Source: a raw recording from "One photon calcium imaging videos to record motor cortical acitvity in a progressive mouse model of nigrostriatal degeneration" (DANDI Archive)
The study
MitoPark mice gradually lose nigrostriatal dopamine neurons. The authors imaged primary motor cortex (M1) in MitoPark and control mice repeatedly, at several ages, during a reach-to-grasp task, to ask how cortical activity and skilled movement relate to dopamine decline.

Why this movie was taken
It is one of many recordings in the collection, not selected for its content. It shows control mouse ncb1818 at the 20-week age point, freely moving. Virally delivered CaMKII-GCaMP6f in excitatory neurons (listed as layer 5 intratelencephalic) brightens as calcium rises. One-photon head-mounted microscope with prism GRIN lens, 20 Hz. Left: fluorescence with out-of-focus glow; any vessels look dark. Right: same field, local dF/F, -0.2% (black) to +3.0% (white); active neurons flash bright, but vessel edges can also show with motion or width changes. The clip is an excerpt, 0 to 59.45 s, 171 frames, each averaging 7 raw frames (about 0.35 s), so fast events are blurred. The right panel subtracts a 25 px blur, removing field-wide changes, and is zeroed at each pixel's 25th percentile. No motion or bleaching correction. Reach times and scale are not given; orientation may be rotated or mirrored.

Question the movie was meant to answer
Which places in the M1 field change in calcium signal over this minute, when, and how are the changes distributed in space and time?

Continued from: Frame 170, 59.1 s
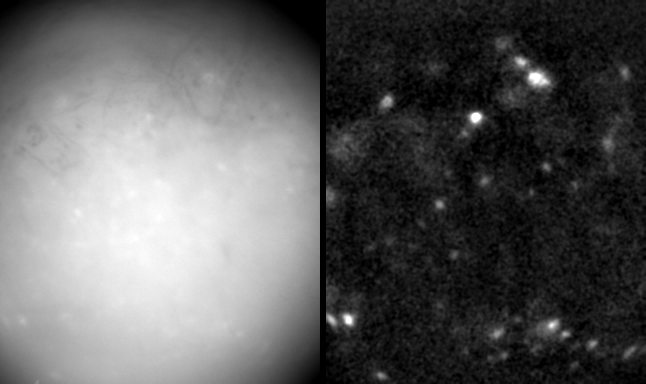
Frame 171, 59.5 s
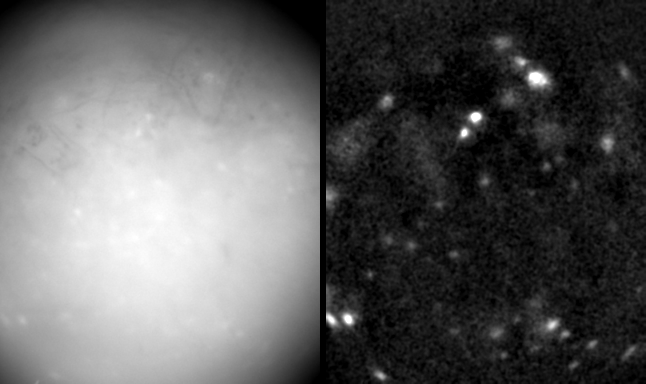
The clip ends with one more neuron joining: the immediate neighbour of the cell that rose at 58.4 s jumps from a faint spot to one of the brightest sources within a single 0.35 s frame, and also shows in raw fluorescence. Its partner stays bright, so calcium from the two overlaps without a shared onset; a burst of spikes in the second cell is the likely cause. A faint thin line leaving the new cell could be a dendrite or axon, but one frame cannot establish that.

The leading near-vessel neuron and the far-half side neurons remain strongly active, while a mid-field cell fades and a source at the opposite side, where the side cluster led at 7.3 s, strengthens modestly. A diffuse mid-field haze is probably blurred neuropil or deeper cells.

Over the minute, activity stayed sparse and distributed, with many cells reused and neighbours only partly coupled. The largest near-simultaneous rises, near 7.3 and 49.0 s, stood out only weakly from ongoing turnover, and no travelling wave was established. The relation to reaching remains unknown.

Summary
Excitatory M1 neurons, listed as layer 5 intratelencephalic cells, raise their calcium when they spike, and GCaMP6f reports this as brightening that outlasts the spikes. From other work, such cells project to the striatum and carry skilled-movement information (PMC10601372), and dopamine reaches the deep layers of M1, where D2 receptor activation raised pyramidal firing (PMC3937764).

Here the population fired sparsely, with small, changing sets of neurons taking turns. A few cells were already active at 0 s. Around 7.3 s roughly a dozen brightened within about a second, then most faded within one to two seconds. Turnover followed: a central cell near 18 s, a margin neuron outlasting its neighbours at 23 s, and separate groups at 33.9 and 38 s. A near-vessel neuron built up from 42 to 44 s and stayed active past 49 s, when another group, at least as large as the first, joined it. A mid-field cell dominated near 54 to 55 s; it was also the brightest cell at 0 s. Several cells were rising again at 59 s. Some signals fell quickly, as when spiking stops; others lasted seconds, probably through repeated spiking.

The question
The movie answers partly. Calcium changes occurred mainly in scattered, soma-sized sources across the field, including the vessel-crossed half, with different cells leading at 0, 18.2, 35.7, 49.0 and 59.5 s. Onsets were mostly staggered. The largest shared rises were near 7.3 s and 48.6 to 49.3 s, but neither clearly exceeded what independently timed cells would produce by chance. No travelling wave was established.

Compact spots that persist across frames, especially those also visible in raw fluorescence, are the firmest evidence. Soft patches and vessel-aligned streaks are ambiguous, since motion was not corrected; field shifts were small, largest at 12.6 and 54.2 to 54.6 s. Local subtraction hides field-wide changes, and the percentile baseline hides steady firing. With no reach times, relation to movement is unresolved, and a single control clip cannot address dopamine decline.

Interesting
1. The same neurons are reused after quiet intervals. The brightest cell at 0 s fires again near 44 s and dominates at 54 to 55 s; one member of the side pair is active at 0 s and near 29, 35, 39, 43 to 45, 53 and 55 s; a cell between the vessels and mid-field fires near 17 and 59 s. This could reflect recurring movements or inputs. I am confident of the reuse, not of its cause. Test: motion-corrected cell tracking aligned to video and reach times.

2. Closeness does not predict joint firing. In the adjacent near-vessel pair, one cell took over from the other at 41 to 42 s, yet they overlapped near 50 s and at 58 to 59 s. A far-half cell and a near-vessel cell far from it, however, rose together near 33.9 s and again near 37 s, with a weaker joint rise near 9.4 s. Shared long-range input could do this; since this pair stands out among thousands of possible pairs, chance is not excluded. Confidence is moderate to low, because scatter and blur subtraction mix neighbours. Test: source demixing, shuffled-time controls on longer recordings and two-photon imaging.

3. Some cells change slowly: ramps or decays over two to three seconds, as at 42 to 44 s, and a step near 18.9 s in the side pair's other member that holds for more than thirty seconds. Sustained spiking or slow calcium clearance could explain this; the step fits clearance poorly. The slow kinetics are moderately certain, the mechanism uncertain. Test: full 20 Hz traces with simultaneous electrophysiology.

